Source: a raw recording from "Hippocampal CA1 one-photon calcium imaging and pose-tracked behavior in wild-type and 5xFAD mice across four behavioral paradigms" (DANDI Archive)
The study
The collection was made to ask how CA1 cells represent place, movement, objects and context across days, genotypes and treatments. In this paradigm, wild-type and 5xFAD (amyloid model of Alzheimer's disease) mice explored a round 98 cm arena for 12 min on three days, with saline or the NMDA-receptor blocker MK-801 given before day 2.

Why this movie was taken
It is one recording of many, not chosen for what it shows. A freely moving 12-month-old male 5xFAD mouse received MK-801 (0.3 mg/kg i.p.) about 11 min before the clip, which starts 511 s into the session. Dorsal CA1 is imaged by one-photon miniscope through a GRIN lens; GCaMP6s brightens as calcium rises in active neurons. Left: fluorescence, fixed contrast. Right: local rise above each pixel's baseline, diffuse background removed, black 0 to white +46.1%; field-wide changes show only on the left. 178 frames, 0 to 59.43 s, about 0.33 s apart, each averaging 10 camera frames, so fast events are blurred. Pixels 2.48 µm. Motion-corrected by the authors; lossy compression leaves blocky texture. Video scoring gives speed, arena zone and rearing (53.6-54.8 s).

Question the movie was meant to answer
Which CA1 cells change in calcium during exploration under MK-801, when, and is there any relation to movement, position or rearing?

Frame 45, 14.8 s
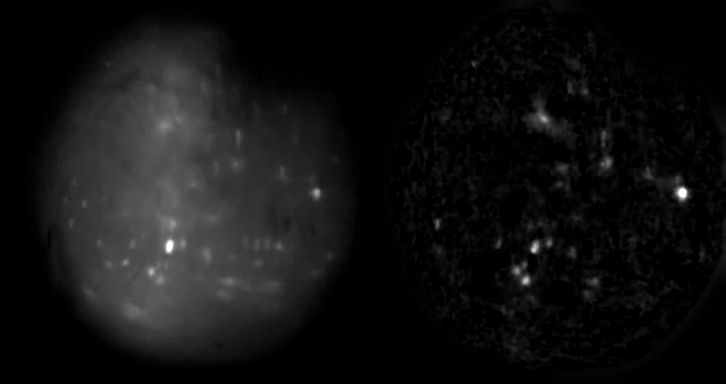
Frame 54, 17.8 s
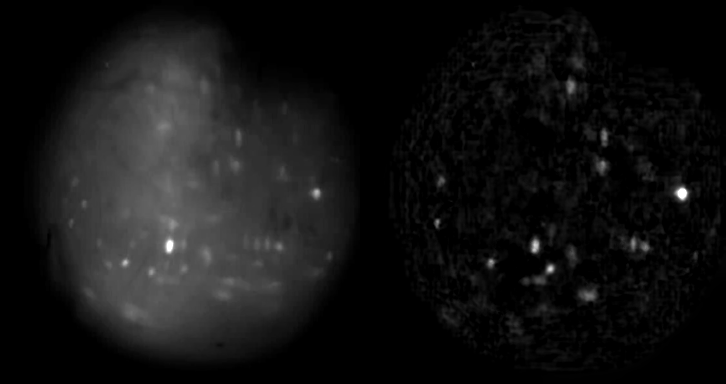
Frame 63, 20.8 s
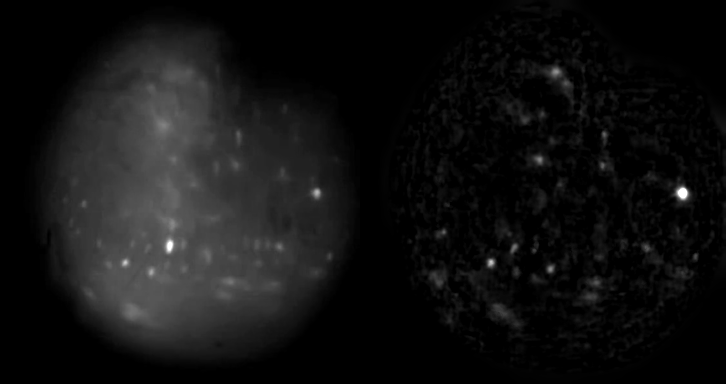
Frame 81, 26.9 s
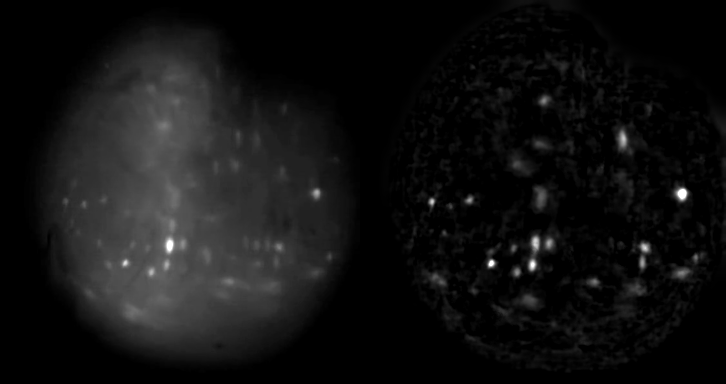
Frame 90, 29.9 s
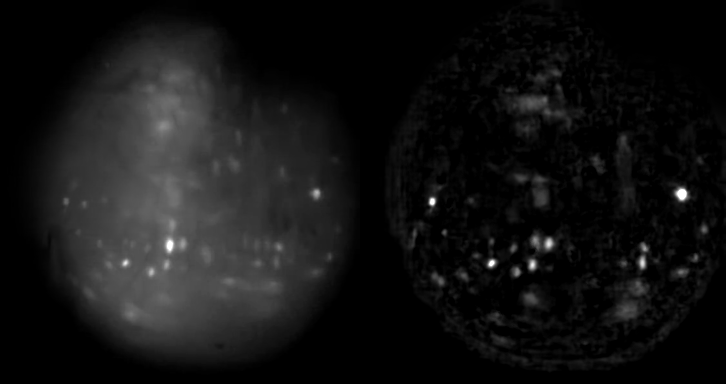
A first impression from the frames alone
One CA1 neuron holds a nearly flat calcium plateau for about 32 s across rest, zone change and a run. Seen: the cell goes from rest to the brightest local signal within about a second near 14 s and stays there to about 46 s; notes give about 2% variation in unclipped raw fluorescence. Known: place-field bursts and GCaMP6s decay normally give separate seconds-long transients. Inference: tonic high-rate firing (perhaps an interneuron or persistently firing pyramidal cell), a saturated indicator, or a calcium set-point shift in an amyloid mouse. The flatness is odder than the duration, because the wild-type comparison in the summary fluctuated. The NMDA blocker makes an NMDA-dependent plateau less likely but does not exclude it.

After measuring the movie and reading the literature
One brain cell's calcium stays flat half a minute
In one moving Alzheimer's-model mouse given a drug, a single hippocampal cell's calcium signal rose in two steps, stayed almost level for about 31 seconds while the mouse walked, stopped and walked again, then sank slowly; of 501 signals measured in six recordings it alone stayed level that long, and the cause is untested.

What is untested comes first: spikes, cell type, indicator saturation and any role of amyloid or MK-801 cannot be determined from this clip. What is seen is a calcium signal in one cell.

A hippocampal neuron imaged with GCaMP6s usually rises quickly and falls within seconds. This compact cell instead climbs from 28 to about 51 display units in the first 7 s, holds for about 6 s, jumps to about 108 around 14.3 s, and stays there for some 31 s with an SD near 2% of signal. From about 46 s it sinks over more than 10 s, back near the first level. The first reader was right about the plateau and wrong that it began at rest.

It is 1 of 501 sources in six clips to hold a level for 60 frames or more: 95 frames, against 44 (15.6 s) for the next, in an untreated wild-type mouse. Short steady tops are not special: 5 of 44 other bright sources have one over 20 frames. At a loose 70% threshold the lead is only 105 v 76 frames. So this is the long end of a range that includes a wild-type cell.

The white disc in the right panel is clipped and proves nothing. The left panel is unclipped, its frame noise is unchanged, the spot keeps its shape, detected neighbours do not step, and equally bright sources fluctuate. The flatness survives 12 ROI choices, and planted one-second pauses are detected. Averaging ten frames could hide pauses well under a second; it could not make a 31-s step. A one-minute excerpt cannot say whether the cell always does this.

What holds it flat? Typical decay times here and ordinary firing rates predict a rougher trace. I favour strong continuous drive read through a compressed indicator, at only 40%. The concave fall and equal SD at both levels fit, though the latter lies near the noise. Against it, the early hold at about a quarter of the rise cannot be saturation, and if this cell's slow fall is its true decay, steady 50 Hz firing suffices without compression. A tonically firing interneuron (25%) and disturbed calcium handling (18%) remain open. Place coding is unlikely: the level survives about 115 cm of travel, a run and a zone exit, but exact position was unavailable.

The record does not mention it and no source paper was found. Nearest is interneuron barrage firing, evoked in slices or anaesthetised mice; new here is only a spontaneous, two-level calcium example in an awake animal, in one cell. The full 12-min trace and days 1 and 3, in the archive, are the next test.

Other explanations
1. Tonic or barrage firing of an interneuron, no saturation needed, about 25%. For: CAG is not limited to pyramidal cells (established knowledge); two held levels resemble two steady rates; equal steadiness at both; PMC3952511 reports 30-48 s of firing at 60-100 Hz. Against: no cell-type marker; the paper's average rate peaks and then changes rather than holding; its CA1 data are slices, another layer, evoked by hundreds of spikes.

2. Disturbed calcium handling in an amyloid-affected or over-expressing cell, about 18%. For: 12-month 5xFAD, high-titre AAV, slow fall, flat at two levels. Against: 1 of 81 sources; wild-type H03 has a milder relative; the signal falls back; no histology.

3. Astrocyte or other non-neuronal cell, about 7%. For: CAG promoter, time scale. Against: compact unchanging spot, 1.6 s rise.

4. Place-field firing while the mouse lingers, about 5%. For: onset at middle-zone entry; mouse nearly still at 20-36 s. Against: about 115 cm of path with a 12 cm/s run, and zone exit without change. Exact position is not available, so not fully tested.

5. Artefact of display, drift, motion correction or compression, about 3%. Averaging 10 frames can hide pauses well under 1 s and makes the trace smoother, but cannot create a 31-s step. Lossy compression could smooth small fluctuations, yet frame noise is unchanged from before the step (1.46 v 1.56). A one-minute excerpt cannot show whether the cell does this all the time.

6. MK-801 or an NMDA-dependent plateau: cannot tell. Wild-type MK-801 mouse F31 has nothing above 25 frames (0 of 37 sources), which does not favour the drug alone. The remaining few percent is unspecified.

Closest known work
Nearest: PMC3952511, opened in passages. Same: half-minute sustained activity of single cells (CA1 neurogliaform cells in slices 47.6 s, up to 62.6 Hz; neocortical ones in vivo 35.7 s, up to 99.5 Hz). Differs: patch clamp, evoked, slices or anaesthesia. Left as new: a spontaneous, two-level, flat calcium signal in an awake moving mouse, one cell, spikes unknown.

Others opened in passages:
- PMC5686812: amyloid mouse, GCaMP6s, abnormally long events; but dendrites in motor cortex, "long" is over 8 s, no flat soma.
- PMC11592077: MK-801, dorsal CA1 miniscope, open field; wild-type, suppressed activity, no plateau in passages seen.
- PMC9723144: CA1 miniscope in 12-month APP/PS1; state-dependent activity changes, no plateau in passages seen.
- PMC12405281: 5xFAD hippocampal one-photon imaging; network measures in fear conditioning.
- PMC11265795: viral indicator causing travelling multi-cell calcium waves; here detected neighbours do not step.
- PMC6428725: CA1 interneuron signals organised by locomotion; this cell is not.
- PMC7794019: sustained calcium after stroke, minutes to hours, bulk photometry.
- PMC8775446: CA1 miniscope events modelled as fast rise, slow decay; no plateau in passages seen.

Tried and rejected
- Flatness from display clipping: true of the right panel, rejected for the left.
- Frozen frames, drift, sensor ceiling, shared field change: rejected.
- Dependence on ROI or ring size: rejected over 12 choices.
- Insensitive measure: rejected by planted gaps; pauses below about 0.5 s not excluded.
- "From rest": rejected.
- Two overlapping cells for the two steps: not supported (centres about 1 px apart, map correlation 0.86, first-step map noisy). A cell directly above or below is not excluded.
- Variance test for saturation: inconclusive, near the noise floor.
- Short steady tops being unique: rejected. 5 of 44 other bright sources have a 20-frame top with SD of 2.0 or less; only the length is exceptional.
- Speed coding: whole-clip correlation -0.62 reflects one plateau overlapping slow periods; within it -0.13.
- Genotype comparison, same cell on other days or through the 12 min: not available.

